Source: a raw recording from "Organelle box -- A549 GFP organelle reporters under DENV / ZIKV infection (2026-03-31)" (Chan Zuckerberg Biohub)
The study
Live A549 human lung adenocarcinoma cells, each well carrying one GFP-tagged organelle marker, were imaged in 3D every 6 h on a spinning-disk confocal, with Dengue virus, with Zika virus, or uninfected (two replicate wells). The collection allows organelles to be compared across these conditions. With this marker there are 9 Dengue, 9 Zika and 17 uninfected fields.

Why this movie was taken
It is one uninfected control field, from well A6; nobody picked it for what it shows. Left: GFP-tagged RAB11A, a marker for recycling endosomes, as a maximum projection that may not span the cells' whole depth, reduced in size, gamma 0.7, brightest parts possibly saturated. Right: label-free phase of the same field, one plane, reconstructed from brightfield. 0.352 µm per pixel. Only 4 frames, at 0, 6, 12 and 18 h after the first frame; in the infected wells filming began a few hours after virus was added. Cells can move, divide or detach unseen between frames. Contrast is fixed; bleaching, drift and focus are uncorrected. The machine-predicted nucleus and membrane channels are not shown.

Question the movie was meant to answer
Without virus, how do the RAB11A signal and the cells' number, shape and position compare across 18 h, as a baseline for infected wells?

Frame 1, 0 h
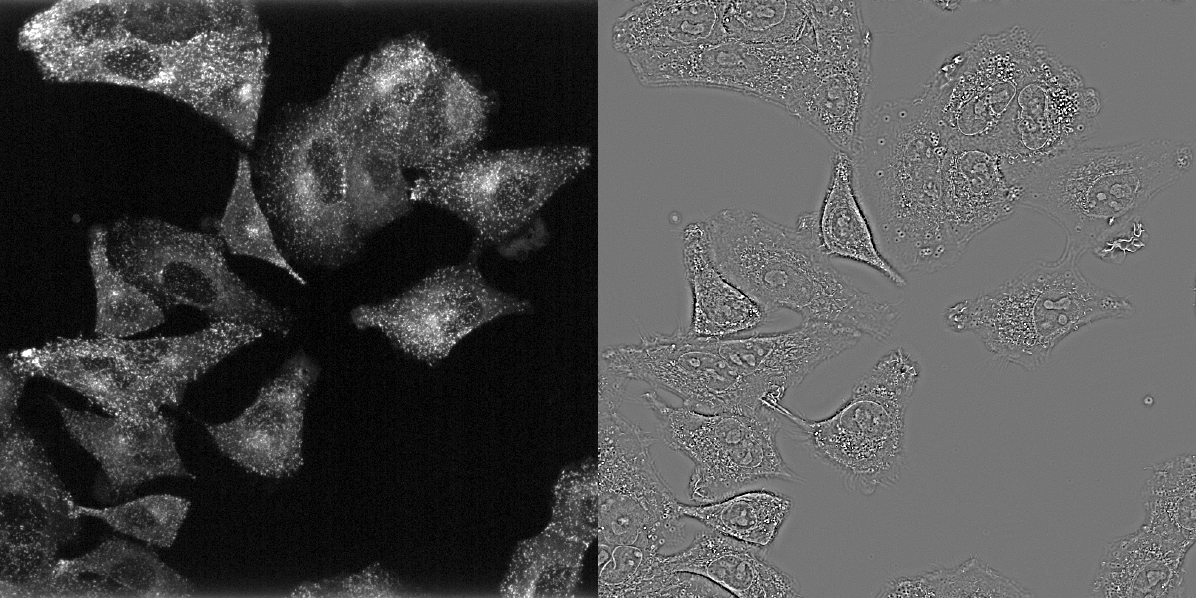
RAB11A is a small GTPase that, when GTP-bound and anchored by its lipid tail, marks recycling endosomes; working with motors and tethers, it returns internalised receptors, integrins and membrane to the cell surface. In other cells these carriers shuttle between a pericentriolar store beside the nucleus and the periphery. Flaviviruses remodel ER membranes and leave through the secretory route, so the infected wells ask whether recycling is disturbed too; this uninfected well shows how far the system varies by itself.

These A549 cells are spread and subconfluent, in loose islands with open substrate between them. Their recycling system looks well distributed: hundreds of RAB11A puncta fill the cytoplasm, and several cells gather a denser cloud beside the nucleus, probably the pericentriolar compartment. Puncta also crowd some narrow tips and one blunt projection, consistent with delivery to protruding or retracting edges, though one frame cannot tell which. The haze between puncta is probably cytosolic RAB11A plus unresolved vesicles, and puncta over nuclei likely lie above or below them in the projection. Signal differs between neighbours, reflecting expression, thickness or both. Phase shows intact nuclei with nucleoli and no obvious rounded mitotic cells; two cells in the large island are packed with coarse granules, perhaps lipid droplets or vacuoles.

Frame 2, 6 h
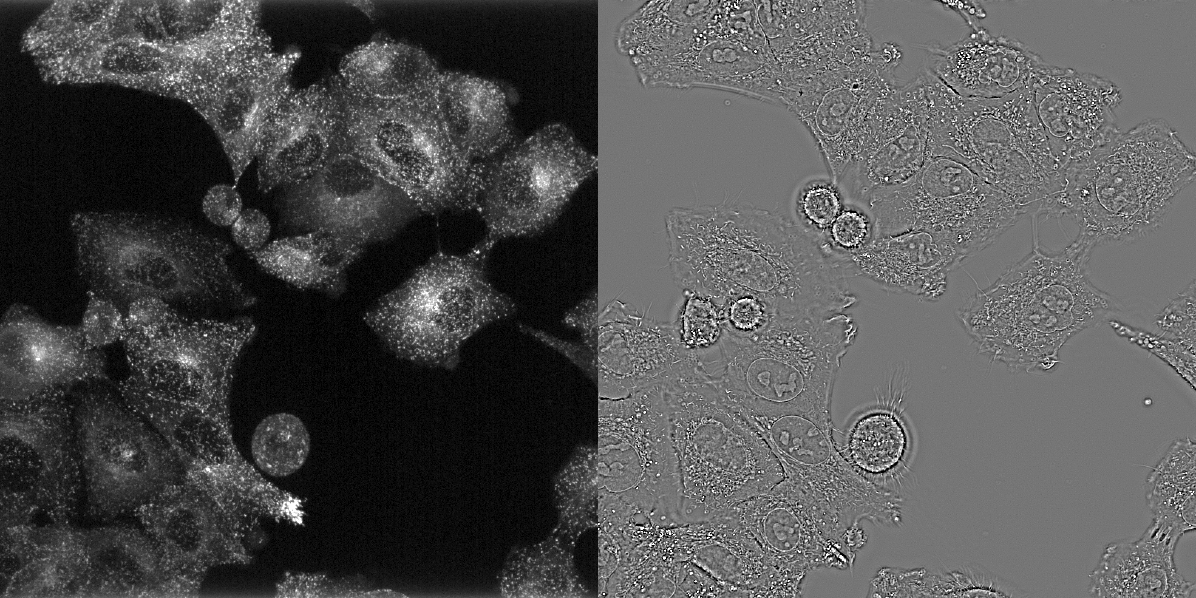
Uninfected cells are dividing and migrating, and their recycling endosomes rearrange with these changes. One cell has rounded into a sphere about 20 µm across, with retraction fibres still anchored to the substrate, so it is probably in mitosis; its RAB11A puncta and small clumps are scattered through the sphere instead of massed beside a nucleus. Two pairs of small cells, mostly round and the best-defined ones about 13 µm across, lie near where the spindle-shaped and narrow triangular cells were, and are probably fresh daughters, although the divisions fell between frames. In HeLa cells, RAB11 and its effector FIP3 also traffic into the cleavage furrow and midbody [PMC3310825], which these frames do not catch.

Meanwhile, spread cells have closed much of the substrate within the lower-left island, and several show a compact juxtanuclear RAB11A focus. One elongated cell packs an intense cluster into a ragged tip, either at an advancing front or a retracting tail, while the bright tip that marked an elongated cell of this island at 0 h is gone. Such accumulations therefore come and go within hours. Of the two coarsely granular cells, one probably keeps its granules beside the nucleus, while in the other they have become sparse or left the focal plane.

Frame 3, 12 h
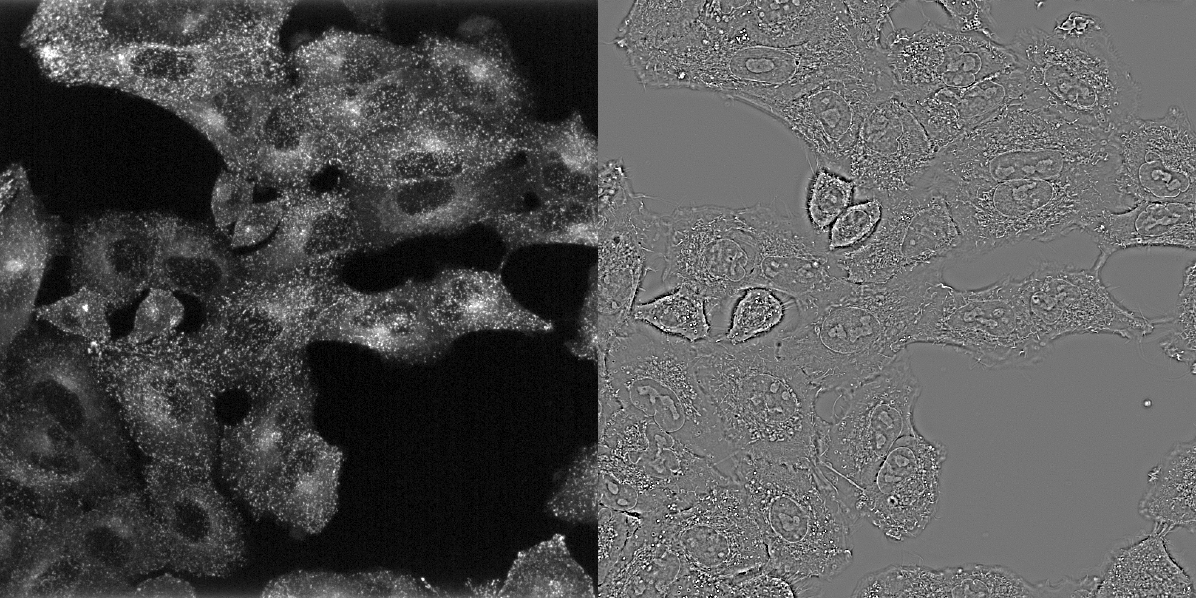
The culture keeps proliferating and knitting together. Where the mitotic cell stood, two flat cells now lie side by side, each with a RAB11A cloud near its nucleus, so it probably divided and its daughters respread and rebuilt their recycling compartments within 6 h. The isolated cell between the islands and the large dim one have probably divided too, since paired nuclei now lie near each former position, though migration could have brought a neighbour in.

The compact pairs are flattening more slowly: one has drawn apart into tapered cells, while the other stays close and lens-shaped.

Spreading cells now bridge the upper and lower islands, leaving narrow gaps. The intense RAB11A cluster at the ragged tip is gone, favouring a transient or retracting structure over a sustained front. In the upper island, a hazy cell with few puncta persists beside punctate neighbours, suggesting stable differences in expression or membrane loading. Across the field, puncta and juxtanuclear foci otherwise persist.

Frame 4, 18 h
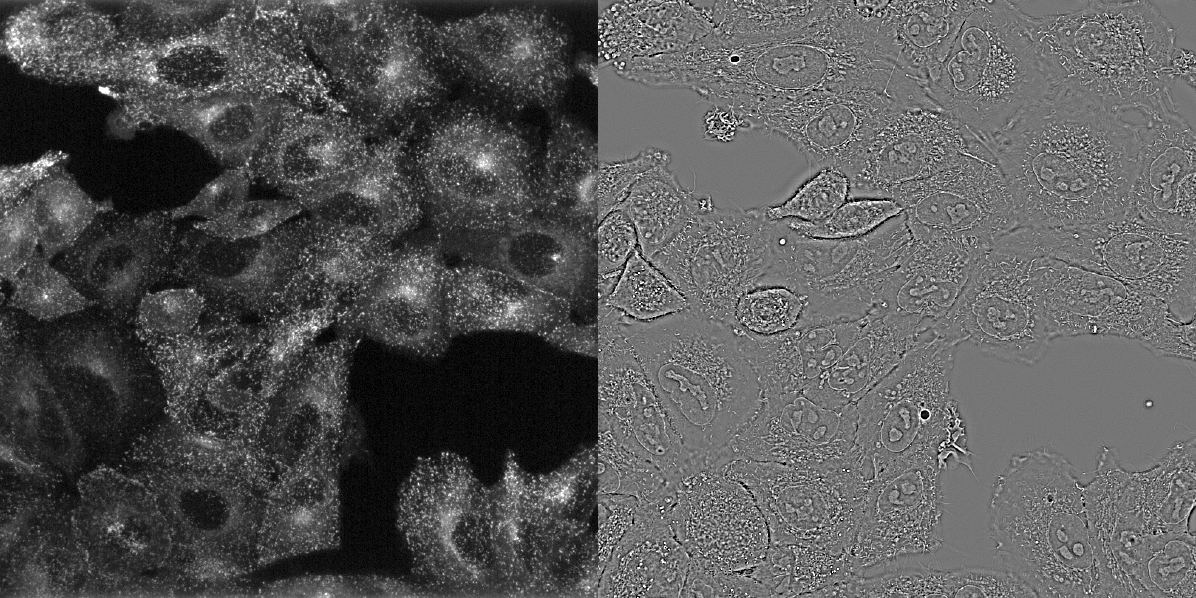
The uninfected cells have nearly sealed their islands into one sheet while keeping their recycling system intact. The gap between the upper and lower islands has shrunk to small holes, and the bridging cell that ended in a RAB11A-tipped taper has probably broadened into contact with its neighbours. Across the remaining open area, a margin that had hardly moved for 12 h now lies about 50 µm further forward. Its cells have wide, ragged edges with puncta up to the margin, though some may have entered from outside. RAB11 recycling probably supports this: depleting its effector RCP slows A549 migration [PMC5739595]. Cells bordering the other open area also carry RAB11A-rich edges.

In the lower island, a broad cell is probably entering mitosis: its outline is rounding, no nuclear envelope or nucleoli are visible, and bright RAB11A has gathered into two central clumps about 10 µm apart. Clustering at separating centrosomes would fit, but spindle poles are unlabelled.

The adjoining small pair has stretched into spindles roughly 30–40 µm long, resembling the narrow cell that stood there at 0 h. Their poor spreading is thus no argument against their being its daughters. In the other pair, one cell stays rounded and its partner has probably become a triangular cell among neighbours. A shrunken granular body on the substrate may be a dying cell or its remains.

Over 18 h, then, division, migration and neighbour-to-neighbour variation rearrange RAB11A without any field-wide loss or collapse of puncta and juxtanuclear foci, a necessary baseline for infected wells.

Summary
RAB11A recycling endosomes return internalised membrane, receptors and integrins to the cell surface. Their arrangement appears to follow cell shape and the cell cycle. At 0 h, spread A549 cells in loose islands hold puncta throughout the cytoplasm, and some have a denser cloud beside the nucleus.

By 6 h one cell has rounded, probably in mitosis, and its puncta are scattered through the sphere. Two compact pairs lie near the former sites of narrow cells. By 12 h two flat cells with juxtanuclear RAB11A occupy the rounded cell's place, so its daughters probably respread and regrouped their endosomes within 6 h. Two other cells have probably divided too. At 18 h another cell is probably entering mitosis, with RAB11A gathered in two central clumps.

Cells bridge the islands by 12 h and leave only small holes there by 18 h, though two larger open areas remain. RAB11A reaches advancing margins, which fits delivery to protrusions but does not show cargo moving. The compact cells spread slowly, two of them stretching into narrow spindles, and one granular body may be dying.

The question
This movie answers partly. Cells cover about 47, 57, 69 and 84% of the field at 0, 6, 12 and 18 h, and a count of nuclei by eye rises from roughly 25 to about 40, through probable division and perhaps arrivals from outside. Most spread cells stay flat; full rounding is limited to a few cells, chiefly at 6 h.

RAB11A organisation is steady. Detected puncta stay at 133–137 per 1000 µm² of cell, and mean signal per cell area falls only about 9%. Another field of the same well and one of the replicate well also gained cover (to 81–83%) with nearly constant puncta density, at 125–131 and 116–118. Variation within one frame is far larger: mean signal in 14 µm patches differs about threefold between the 10th and 90th percentiles. Infection effects should therefore be compared per cell and at similar crowding, and local differences alone are not evidence of infection.

The small drop in brightness cannot be separated from expression, thickness, focus or bleaching. Six-hour gaps hide divisions and deaths, and three fields from two wells cannot represent all 17 controls.

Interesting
1. Two of three narrow, poorly spread cells at 0 h seem to give rise to compact pairs at 6 h. Two cells of one pair have become narrow spindles by 18 h, resembling their probable parent, and one cell of the other stays round, while the large rounded cell's probable daughters flatten by 12 h. Weak adhesion might pass to daughters, or crowding might confine them. Lineage is moderately certain, cause uncertain. Test with 10-min imaging, paxillin staining and sparse replating.

2. Intense RAB11A clusters appear at cell tips or edges at 0, 6 and 18 h, three to four times the typical cell signal. Those at 0 and 6 h are gone by the next frame, while one blunt outer edge of the upper island stays rich throughout. Carriers may gather at certain protrusions or retractions, or membrane may simply be folded there. The clusters are clear, their meaning is not. Test with minute-scale imaging alongside a membrane dye and integrin β1.

3. The probable early mitotic cell at 18 h has RAB11A in two clumps about 10 µm apart, whereas the rounded cell at 6 h has it scattered. In metaphase human cells recycling endosomes carry the centrosome proteins pericentrin and γ-tubulin [PMC8933627], so RAB11A may gather at separating centrosomes and disperse later. With one cell of each kind this is a guess. Test with a DNA dye, a centrosome marker and 2-min imaging.

4. Coarse granules fill two cells at 0 h, probably persist in one of them at 6 h, and fill a corner cell at 18 h. They could be lipid droplets, vacuoles or, since A549 cells resemble alveolar type II cells, lamellar bodies. Confidence in identity is low. Test with BODIPY, LysoTracker and ABCA3 staining; droplets would matter because Dengue capsid protein gathers on them [PMC2760139].

